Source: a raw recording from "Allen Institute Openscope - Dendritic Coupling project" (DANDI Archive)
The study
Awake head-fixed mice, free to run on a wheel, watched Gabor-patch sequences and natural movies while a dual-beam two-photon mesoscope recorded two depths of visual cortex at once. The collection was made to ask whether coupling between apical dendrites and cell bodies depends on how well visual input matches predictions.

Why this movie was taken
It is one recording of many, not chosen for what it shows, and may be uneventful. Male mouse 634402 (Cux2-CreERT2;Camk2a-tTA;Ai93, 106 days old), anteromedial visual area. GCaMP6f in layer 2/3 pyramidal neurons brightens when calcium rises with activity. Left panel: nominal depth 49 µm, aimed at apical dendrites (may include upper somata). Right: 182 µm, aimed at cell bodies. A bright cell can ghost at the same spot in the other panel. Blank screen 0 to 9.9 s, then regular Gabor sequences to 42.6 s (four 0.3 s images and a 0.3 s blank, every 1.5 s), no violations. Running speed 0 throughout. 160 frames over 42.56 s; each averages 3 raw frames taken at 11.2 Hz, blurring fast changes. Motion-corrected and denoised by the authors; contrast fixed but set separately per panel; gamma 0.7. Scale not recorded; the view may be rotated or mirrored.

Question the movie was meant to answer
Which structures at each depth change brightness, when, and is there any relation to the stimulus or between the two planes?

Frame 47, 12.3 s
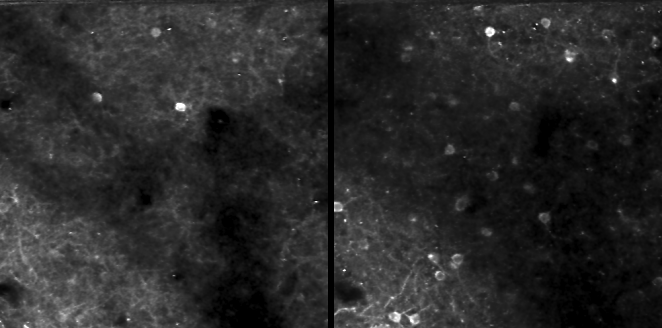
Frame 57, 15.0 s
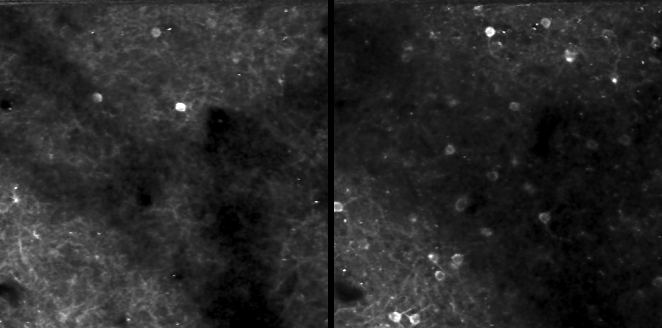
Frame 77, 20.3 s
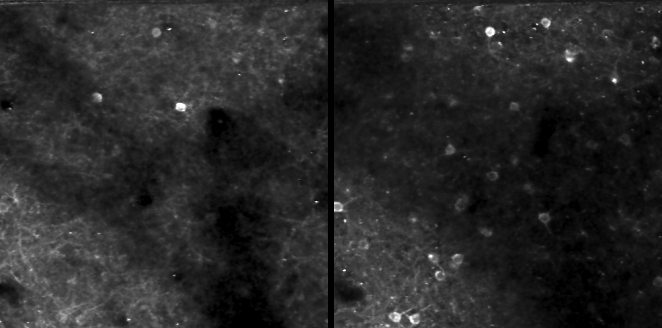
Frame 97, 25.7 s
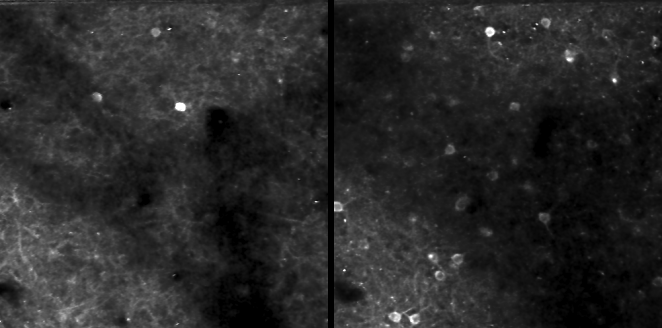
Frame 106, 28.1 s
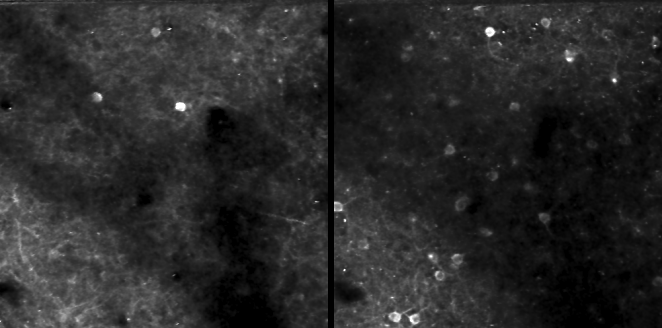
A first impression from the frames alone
Deep processes and a shallow partner flash at one late phase of the Gabor cycle, in a minority of sequences. Seen (logged frame by frame): clear flashes at 11.0, 12.3, 13.9, 16.9, 21.4, 33.5 and 34.8 s all fall about 0.9-1.1 s into the 1.5 s cycle, although the gaps between them are irregular. A spread of about 0.2 s is no wider than one averaged frame (0.27 s), so the true jitter could be smaller. Known: GCaMP6f rises fast, so the drive probably comes near the third or fourth image. Inference: an occasional tuned or position-specific response, all-or-none by sequence. A free-running rhythm would have to fit the 1.5 s grid by chance. The shallow partner is several times too bright for a ghost.

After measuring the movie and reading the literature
One neuron fires late in Gabor cycle
Branches of what looks like one neuron in a mouse visual area lit up at nearly the same moment of a repeating picture sequence in 7 of 21 repeats, and the day before they did so in 5 repeats, about 0.4 s later in the cycle; why they do this was not tested.

What could not be tested comes first. There is no orientation record, no raw-rate trace, and stimulus times are rounded to 0.1 s, so tuning and the driving image remain inferences.

The flashes are real. Thin processes in the deep plane and one spot at the shallow plane's lower edge brighten together at all seven listed frames. They correlate at about 0.9 with each other and not with the two bright somata beside them. The shallow spot is 2.6 to 12 times too bright to be a ghost of the same place below, and the tissue is still. Outlines drawn only from a blank-period flash recover the same events.

Fitted onsets fall 0.97 s into the 1.5 s cycle with a spread of about 0.04 s. Random placement does this about 4 times in 100,000; counting the first three sequences as one still gives 8 in 10,000. Only 7 of 21 sequences respond, and the sizes are graded. Averaging three frames and the authors' denoising blur each onset and could bias it by about a tenth of a second, but cannot create a lock to the cycle. The 42 s excerpt limits the count.

The same arbor appears in the previous day's movie (spatial correlation 0.80-0.82). Five events, two weak, are again locked, near 1.35 s. In the precursor study positions were fixed within a day and redrawn between days, and orientation was redrawn each sequence. A cell driven by one image would then lock within a day, fail often, and move overnight. I favour this, at about 60%, within an 85% confidence in stimulus locking of some kind.

Several results do not favour it. The shift is 0.39 s rather than 0.3 s. Two other sites hint at the same shift on one event each, so a clock offset between sessions is not excluded, and the field-average check had no power to decide. One of those sites also fires in some of the same sequences. Against a common cause, a third site fires at a different phase, 0.43-0.69 s, in four of four events. Finally, in both sessions the one clear blank-screen flash lies within 0.09 s of the extrapolated phase (chance 0.013, noticed afterwards), which leaves about 4% for timing that outlasts the stimulus.

No paper on this dataset was found. Gabor-locked somata and dendrites are in print (PMC10192216), as are element-selective layer 2/3 cells (PMC10849505). New here is one AM arbor at two depths on two days: a new case of a known kind.

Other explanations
1. Ghost, motion, frame aliasing or mask choice: under 2%. Ghost ratios, shifts and independent masks speak against it.
2. Stimulus-clock offset between the sessions: about 20% for the between-day SHIFT only; it cannot make the within-day locking. For: two other sites suggest the same shift on very few events. The field-average cycle profile could not decide: it shows no significant modulation on either day (p 0.71-0.99), so it has no demonstrated power.
3. Free-running rhythm: about 4%. It needs a period within about 0.2% of 1.5 s in two sessions, with many silent cycles. For: both clear blank flashes lie on the grid (chance 0.013, post hoc).
4. Entrained or expected timing outlasting the stimulus: about 4%. Same two flashes; stimulus history before the clip unknown.
5. Gray-onset or omission-like response: about 10% for the day before (0.15 s after gray); not for this movie, where onset precedes the gray.
6. Shared late-phase drive to several cells: about 10%. For: (454,265) fires in the same sequences at frames 42, 47, 64 and 126. Against: left-panel events are not clustered (vector strength 0.17) and (385,155) has another phase.

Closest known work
Nearest opened: PMC10192216. Same: mouse line, 1.5 s A-B-C-D-gray design, Gabor-locked responses of somata and dendrites with single-sequence traces. Differs: an earlier dataset in visual cortex with dendrites and somata imaged as separate planes. Left as new: one AM arbor at two depths on two days with its late phase and apparent shift.
PMC10860604 (opened): orientation decodable from V1 somata and dendrites, in dendrites mostly late in the sequence (D/U-gray). Differs: population decoding.
PMC10849505 (opened): mouse V1 L2/3, ABCD gratings; element-selective cells, and a group active about 300 ms after gray onset. Differs: somata, trial averages.
PMC6974354 (search opening only): coupled soma and tuft signals, V1 layer 5.
PMC7132908 (search opening only): sparse, unreliable V1 responses at perceptual threshold.

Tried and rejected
Paired bright somata as source: uncorrelated. Ghost and motion: rejected. Mask circularity: rejected with independent masks. Soma in mouse 655042: two blocks above 0.9, but bursts, mixed phases and running, so not counted. Natural-movie control: too few events. Day-before shallow fit for frame 88 failed, and the deep fit for 155 is small, so these two are weak. Field-average profile as a clock check: null without demonstrated power. C versus D: not decidable.

